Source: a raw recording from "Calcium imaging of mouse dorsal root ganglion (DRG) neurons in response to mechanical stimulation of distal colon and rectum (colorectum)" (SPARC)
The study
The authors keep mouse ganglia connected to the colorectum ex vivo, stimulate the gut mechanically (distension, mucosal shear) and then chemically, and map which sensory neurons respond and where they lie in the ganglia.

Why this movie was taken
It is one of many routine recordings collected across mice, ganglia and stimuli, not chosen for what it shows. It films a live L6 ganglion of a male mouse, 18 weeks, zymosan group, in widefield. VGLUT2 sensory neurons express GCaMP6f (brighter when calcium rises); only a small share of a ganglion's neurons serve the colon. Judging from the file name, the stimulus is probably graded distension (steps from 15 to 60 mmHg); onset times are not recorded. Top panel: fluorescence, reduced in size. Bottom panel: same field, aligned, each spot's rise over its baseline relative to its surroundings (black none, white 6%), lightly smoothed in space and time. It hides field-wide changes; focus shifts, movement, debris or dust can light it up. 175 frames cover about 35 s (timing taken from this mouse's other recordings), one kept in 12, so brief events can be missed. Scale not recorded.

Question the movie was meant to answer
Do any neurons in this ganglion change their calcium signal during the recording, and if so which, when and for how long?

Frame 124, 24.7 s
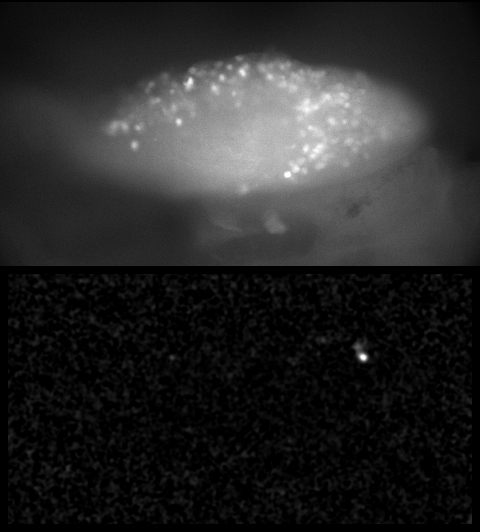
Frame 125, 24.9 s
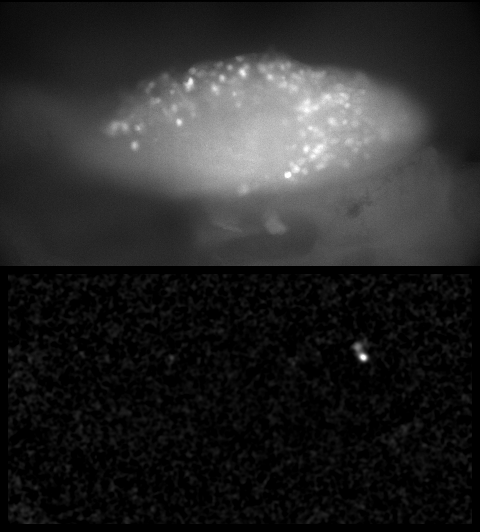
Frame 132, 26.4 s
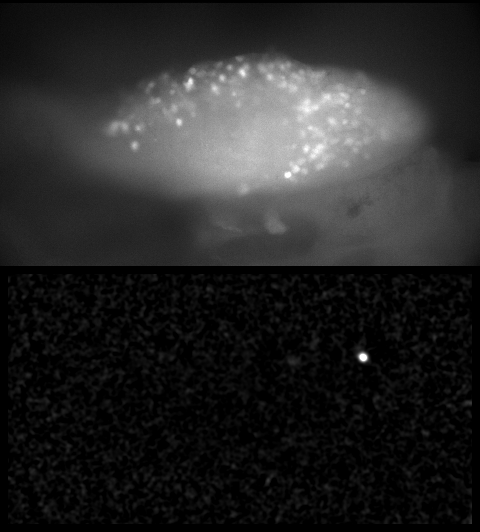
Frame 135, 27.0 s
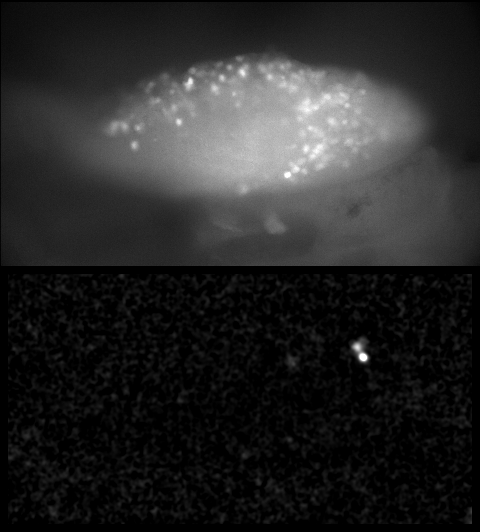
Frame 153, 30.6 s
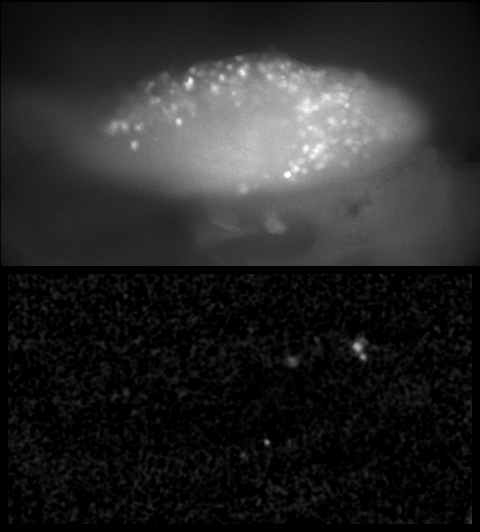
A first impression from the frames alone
Adjacent neurons take opposite courses when a dimming period ends. At both late period ends the two touching cells diverge. After about 24.8 s the first cell falls while its neighbour keeps loading calcium (about 10% to 17% above rest). After about 31.3 s the first cell declines while the neighbour, nearly recovered at 30.8 s, climbs back to the ceiling by 31.8-32.0 s and stays there until about 34 s. In the fourth period the neighbour falls from 29.4 s, while the presumed stretch continues. If dimming marks distension (inference), the neighbour behaves as a delayed, afterdischarge or release-driven afferent beside an ON-type cell. It may sense a contraction or wall tension and not pressure as such. The upturn begins slightly before the field brightens, which weakens a pure OFF response. Two cycles are few.

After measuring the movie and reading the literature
Two neighbouring gut-sensing neurons part ways twice
Two touching sensory neurons moved in opposite directions just after two of four probable gut stretches, but the second neuron stayed silent in another stretch recording of the same ganglion, so what drives it cannot be told.

The interpretation needs pressure, valve timing, gut movement and repeated trials. None exists, and the two tests I could run did not favour it: B's rise across period ends does not beat chance (8.5% of circular shifts are as large), and it does not repeat in the one fair comparison movie.

The observation itself holds. Two touching, unsaturated cell bodies follow different courses. B reaches 19.3%, against 4.0% for the 99th percentile of null discs, and A is near rest when B is maximal, so spilled light is not the reason. From frame 111, only 5 of 59 short windows show A falling while B rises, and all 5 start just after the third or fourth dimming period. That is 2 of 4 ends in this movie. The measurements are from raw aligned frames, so the clipped, smoothed panel did not make them.

Dimming probably marks distension. The four periods last about 5 s, like the published 15, 30, 45 and 60 mmHg steps, and the ganglion shifts with them. A control cell in another run follows the first two periods clearly and later ones less so.

What B means is open. Against release: its first rise starts 2 s before period 3 ends, and ends 1 and 2 give nothing. In Lyr1_2d, B stays silent at three ends while A responds as strongly; added transients of 4% were found in 40 of 40 trials. In all, 2 of 7 ends fit. That run stops before its last release. For release: B's last upturn, frames 153.25-155.5, overlaps a ganglion shift at frame 155, before the field brightens at 157. My first draft said the upturn excluded release; that was too strong. B's fall inside period 4 also argues against plain pressure coding.

A is a stretch-responsive cell that recurs in both same-plane distension runs and during shear. It was already falling from frame 138, and its jump at the light change is probably partly artefact.

I favour, at about 45%, an irregularly bursting, late-recruited afferent. Delayed or afterdischarging, contraction-sensing and release-driven cells remain possible. All of this rests on one B cell in one run.

The nearest paper opened, PMC6513768, uses the same ganglion, indicator and steps. Neither it nor PMC7991386 describes such a pair in what I read. Contraction-responsive, sensitised silent and spontaneously active afferents are known kinds. What is left as new is a single pair's divergence, of modest interest.

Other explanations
Delayed high-threshold response or afterdischarge, about 20%. For: B starts in period 3 and stays high through the gap, when pressures are presumably highest. Against: it falls inside period 4, and in Lyr1_2d it is silent through all of period 3 and 22 frames of period 4.
Contraction or wall-tension afferent, about 15%. For: timing free of pressure; muscular afferents respond to contraction; nifedipine is in the 2019 Krebs but was not found in the 2021 text. Against: no gut movement filmed; no ganglion shift at B's first rise.
Release-driven (OFF), about 12%. For: B's last upturn (153.25-155.5) overlaps a ganglion shift at frame 155, and movement leads the light by a frame or more at several ends, so the upturn preceding the brightening at 157 does NOT exclude release. I withdraw that argument from my first draft. Against: 2 of 7 ends, and the first rise precedes its end.
Optical artefact, about 3%: see tried_and_rejected. Unlisted causes, about 5%.

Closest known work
Nearest: PMC6513768 (opened, passages): same laboratory, L6 GCaMP6f, 5-s graded steps, same functional classes; the caption of Figure 3B suggests distension traces. Differs: nifedipine present; no off or delayed class in the passages read. Left as new: only one touching pair's divergence, in one run.
PMC7991386 (opened): same set-up and classes, no such pair described.
PMC6288476 (opened, passages): muscular afferents respond to contraction; some silent afferents become mechanosensitive. B could belong to either; no paired time courses found.
PMC3791392 (opened, passages): maintained stretch gives maintained firing in mouse rectal afferent endings; no B-like behaviour seen in the passages.
PMC5298880 (opened, passages): irregular spontaneous firing in human rectal nerves; makes irregular bursts unremarkable, but another species and nerve trunks.

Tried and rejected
Crosstalk: A near rest while B is maximal. Saturation: raw unsaturated. Null discs: B far above. Projection, averaging, excerpting: signals measured on raw, aligned single frames, so the panel's clipping and temporal smoothing did not create them; keeping one frame in 12 limits timing to 0.2 s and could hide short events. Motion: shifts are sub-pixel, but A's jumps near 100, 132, 157, 165 coincide with light or shift jumps and are probably partly artefact; A's small post-minus-pre values may carry some of it too. Dropping frames 155-157 moved B's upturn only between 153.25 and 155.5. A scan of five distension movies gave no convincing second release-driven cell. Positive control: cell (113,338) in Lyr1_2d means 13.9% and 8.2% in periods 1-2, 6.0% and 2.6% in gaps; locking is weaker later.

